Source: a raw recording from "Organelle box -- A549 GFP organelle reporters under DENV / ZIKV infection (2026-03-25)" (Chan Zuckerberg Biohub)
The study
Live A549 human lung adenocarcinoma cells, each well carrying one GFP-tagged organelle marker (NPM1, H2BC21, ACTB, SLC3A2 or G3BP1), were imaged in 3D every 6 h on a spinning-disk confocal under four conditions: two uninfected wells, one Dengue-virus well and one Zika-virus well.

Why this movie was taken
It is one field of the uninfected control, well A2, one of 16 uninfected fields with this marker (wells A2 and B2); 9 Dengue and 9 Zika fields are the counterparts. It was not chosen for what it shows. Left panel: GFP-tagged H2BC21, a chromatin marker, as a maximum projection that may not span the cells' whole depth, shown with gamma 0.7; the brightest parts can saturate. Right panel: label-free phase of the same field, one plane, reconstructed from brightfield. Scale 0.353 µm per pixel. There are only 4 frames, at 0, 6, 12 and 18 h after the first, so cells can move, divide or detach unseen between frames. No virus was added to this well. Bleaching, drift and focus were not corrected.

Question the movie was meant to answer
Without virus, what do the chromatin, shape, number and position of the cells look like over 18 h, as a baseline for the infected wells?

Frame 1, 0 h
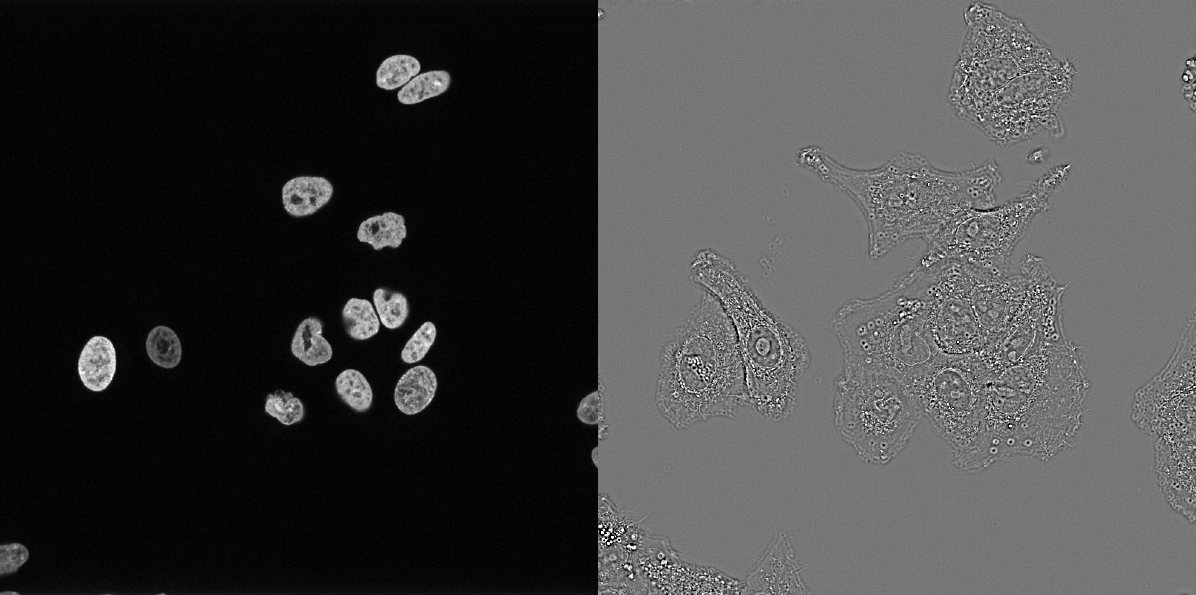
These A549 cells, a lung adenocarcinoma line that grows as flat, adherent epithelial islands, are in interphase, and most are gathered in small groups with open substrate around them. H2BC21 is a core histone H2B, so its GFP tag sits in nucleosomes and reports how DNA is packed. Between divisions chromatin stays decondensed around nucleoli; at mitosis it compacts into chromosomes, and in apoptosis it collapses into dense fragments. Dengue and Zika replicate in the cytoplasm on ER membranes, yet some of their proteins enter the nucleus: in liver cells dengue capsid binds core histones, H2B among them, and disrupts nucleosome formation (PMC3164731), and Zika NS5 forms intranuclear shells (PMC6953166). Chromatin changes in those wells could therefore be direct or indirect; this uninfected field shows what happens without virus.

Thirteen nuclei lie wholly in view, and none shows a mitotic figure or apoptotic fragments. Their chromatin is finely textured, with H2B-poor holes that are probably nucleoli; in the dimmer nucleus of the left-hand pair, the largest hole matches a central body in phase. That dimness more likely reflects lower tagged-histone expression than looser chromatin.

Nuclear shape already varies without virus: most are smooth ovals, but several are indented, scalloped or lobed, including a crumpled one at the main island's edge. Phase shows well-spread cells, some with long, tapering extensions that suggest migration.

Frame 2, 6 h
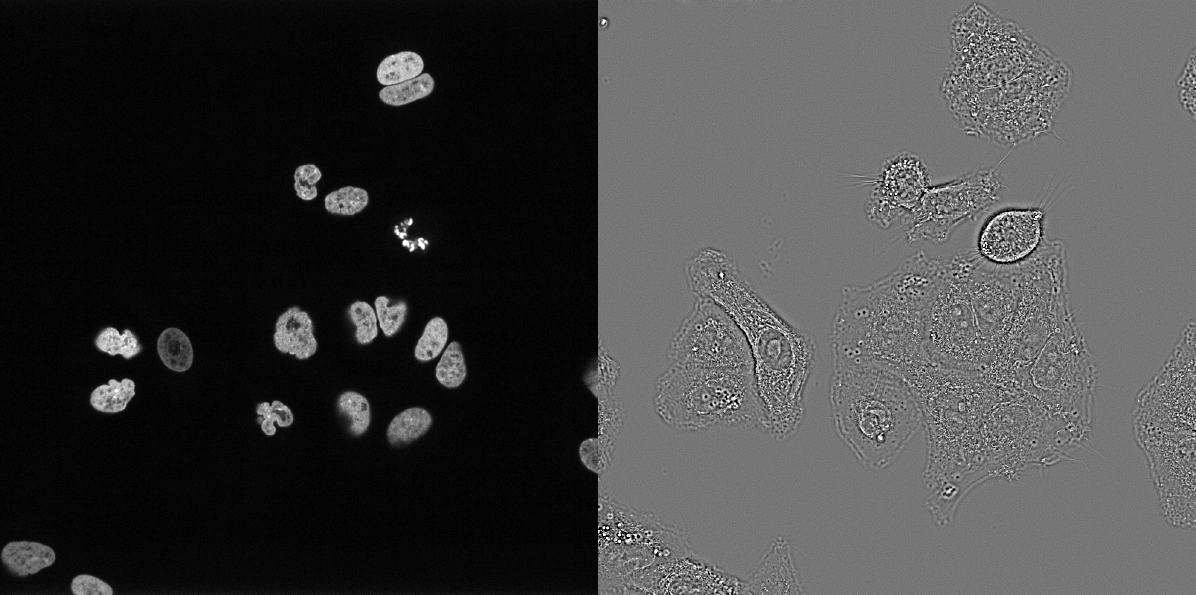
The uninfected culture is proliferating: 13 whole nuclei have become 16, best explained by three divisions completed between frames, two of them clear. The bright nucleus of the left-hand pair, large and smooth at 0 h and so probably late in the cycle, is now two smaller nuclei, one in each of two adjoining cells; its dim neighbour stays undivided. Above the main island, one spread cell appears replaced by two compact cells; fine retraction fibres around one suggest recent rounding. Several presumed daughters are notched or lobed, perhaps from uneven nuclear re-formation.

Inside the island one more nucleus has appeared at the right, but its parentage is uncertain. The slim nucleus there at 0 h was small for a cell about to divide (about 128 µm², against 225–231 µm² for the two clear mothers), and a similar slim nucleus remains. The large nucleus below it, with coarser, more threaded chromatin, is the likelier mother, unless a nucleus lay outside the captured depth at 0 h.

Next to the two compact cells, another cell has rounded up, its H2BC21 compacted into bright clumps in a broken arc. The smooth, unblebbed outline favours prometaphase, but such separate clumps could also mean faulty mitosis or early apoptosis.

The crumpled nucleus is more deeply lobed yet uncondensed, so severe lobing persists here without virus or evident death.

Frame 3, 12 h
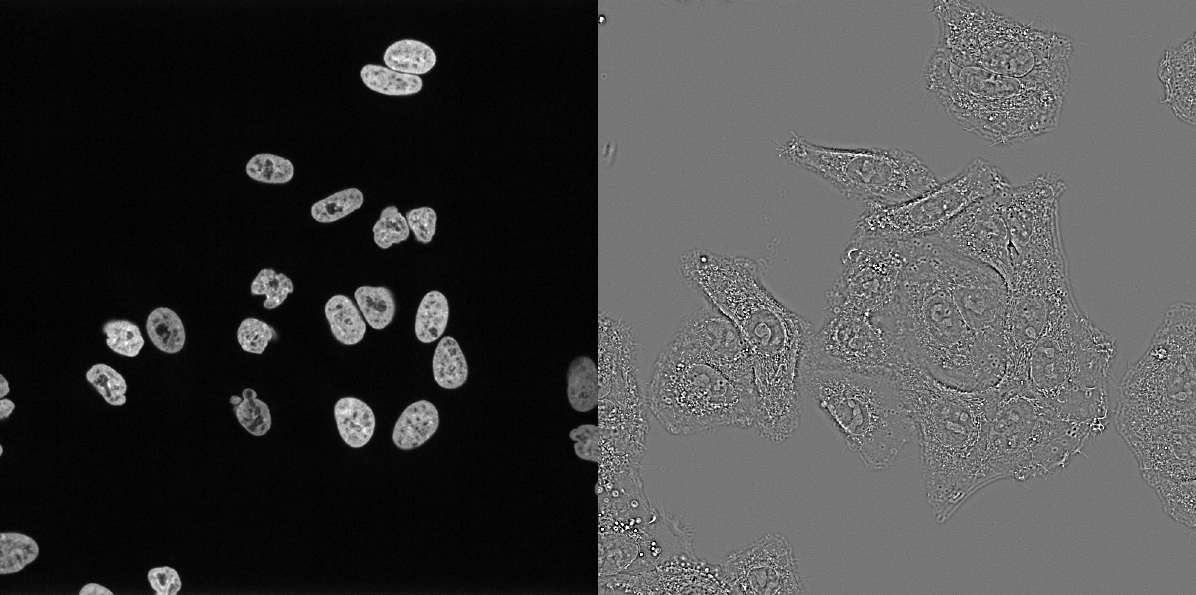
The culture keeps dividing, and new daughter nuclei are settling into interphase. The rounded cell with clumped H2BC21 has probably given the two adjoining, decondensed nuclei now in its place, inside cells that have spread onto the island. This supports prometaphase and argues against apoptosis, though one daughter is lobed and about a quarter larger in area, so imperfect segregation remains possible. The large nucleus at the island's left is also replaced by two small, irregular ones, the best sign of a second division; whole nuclei rise from 16 to 18.

Earlier daughters are smoothing: the notched nucleus above the island has grown from about 111 to 161 µm² and is now an oval, its cell elongated and its retraction fibres gone. Nuclear expansion and flattening during spreading probably drive this, although differences in captured depth may contribute. The island's central pair has rounded too, but it was already present and notched at 0 h, so notches are not only a mark of recent division. In phase one curved border encloses both of its nuclei, so they may share one cell.

The dim left-hand nucleus has roughly doubled its H2BC21 brightness while enlarging slightly; its neighbours changed little. Tagged histone has probably accumulated.

The crumpled nucleus has become an oval with two small buds. Its severe lobing was therefore partly reversible, and its cell stays spread, without signs of death.

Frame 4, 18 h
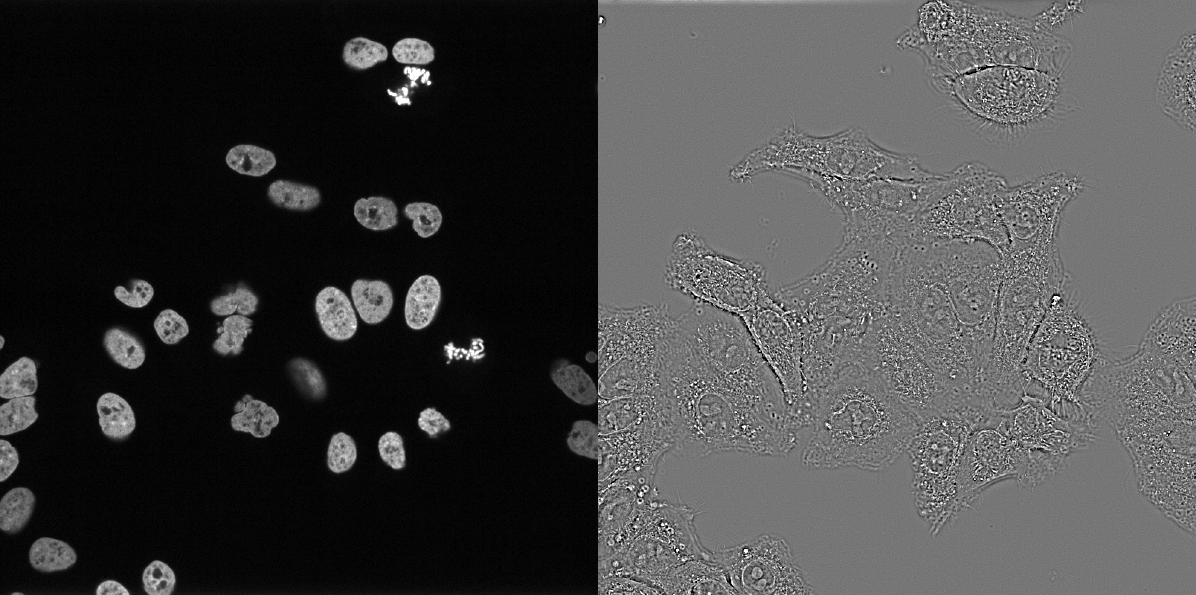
The uninfected culture is still cycling: two cells are now in mitosis, and the 18 nuclei followed so far have become about 22, including both mitotic sets. In the top group and at the main island's right, H2BC21 has compacted into intense chromosome clumps inside rounded cells that keep retraction fibres, which fits mitosis better than apoptosis. At the island's right, separate chromosomes form a rough bar about 16 µm long, probably late prometaphase nearing alignment. In the top cell they form two unequal groups linked by a few chromosomes, with no cleavage furrow, so prometaphase fits but abnormal alignment remains possible.

The other top nucleus has probably divided, as two smaller nuclei sit where it lay. So has the dim left-hand nucleus: two small nuclei, one hooked, lie in cells with sharp new borders. Its bright neighbours have enlarged and smoothed, as earlier daughters did. Three small nuclei replace two large ones at the island's base; a blurred nucleus nearby may be a fourth daughter, lying outside the captured depth.

Smoothing is not universal. Of the pair left by the earlier rounded cell, the larger nucleus is now oval but the smaller keeps a notch; the two irregular nuclei at the island's left stay lobed and budded, and the crumpled nucleus is multilobed again, though larger. Its rounding at 12 h was therefore temporary, so lobing alone would not indicate infection.

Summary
These uninfected A549 cells kept cycling. H2BC21 reports each nucleus moving from textured interphase chromatin into condensed chromosomes and back. At 0 h, 13 whole nuclei were in interphase. By 6 h there were 16 sets, best explained by three divisions, two of them clear, and one rounded cell carried clumped chromatin. By 12 h two decondensed nuclei lay in its place, so it was probably in prometaphase, and another division brought the count to 18. By 18 h there were about 22 sets, two of them mitotic; divisions probably occurred in the dim left-hand cell, the top group and the island's base.

Dividing cells rounded while keeping some attachments, then their presumed daughters spread again. Many new nuclei began small and notched (about 110–160 µm²), then enlarged and smoothed within about 6–12 h (about 160–190 µm²), probably through nuclear expansion and flattening, though some kept notches or lobes. The main island stayed cohesive while its edge cells spread and shifted, and more cells came into view at the left. No followed cell clearly died.

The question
The movie answers partly. All four frames show the baseline: decondensed, finely textured chromatin with probable nucleolar holes in most cells, well-spread bodies, and nuclei that are mostly oval but often notched or lobed. Nuclear number rose from 13 to about 22, which implies a doubling time near one day if this small field is representative. Condensed, rounded cells at 6 and 18 h, and lobed nuclei in every frame, show that neither feature alone would indicate infection; three other uninfected fields also contain both. Positions changed modestly, with groups largely intact. Six-hour gaps leave parentage inferred, least securely at the island's right: if the nucleus added there by 6 h was a new daughter, it or one of its near neighbours must have re-entered mitosis within 18 h, faster than the population average. Changes in captured depth also alter apparent nuclear size and brightness. One field cannot give well-to-well variation or show whether infected cells differ.

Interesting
1. The crumpled nucleus was deeply lobed at 6 h, nearly oval with buds at 12 h and multilobed at 18 h, while its cell stayed spread. Its envelope may be weak or unevenly loaded by the cytoskeleton. The shape change is clear, apart from some effect of captured depth; the cause is a guess. Lamin imaging every few minutes, with and without actomyosin inhibition, would test it.

2. None of the three mitotic cells caught had a compact metaphase plate; one had a rough bar of separate chromosomes, and two had scattered groups. Prometaphase may be prolonged or segregation error-prone: one presumed daughter pair looked unequal, and another stayed lobed. Against a general block, other uninfected fields include a compact bar and cleanly separated late-mitotic pairs, and the 6 h cell here did divide. Confidence is low with three cells. Minute-scale imaging with spindle and centromere markers, compared with untagged and less-illuminated cells, would test it.

3. The dim left-hand nucleus roughly doubled in H2BC21 brightness between 6 and 12 h while growing slightly and its neighbours held steady; its probable daughters matched those neighbours at 18 h. Because it brightened while enlarging, simple concentration into a smaller nucleus does not explain the rise. Histone made in S phase could contribute, but its captured total rose about 2.4-fold, more than one round of replication requires, so tagged-histone expression may have risen too, unless captured depth changed. Confidence is moderate for the rise and low for the cause. Integrated 3D intensity alongside a PCNA reporter would separate these.

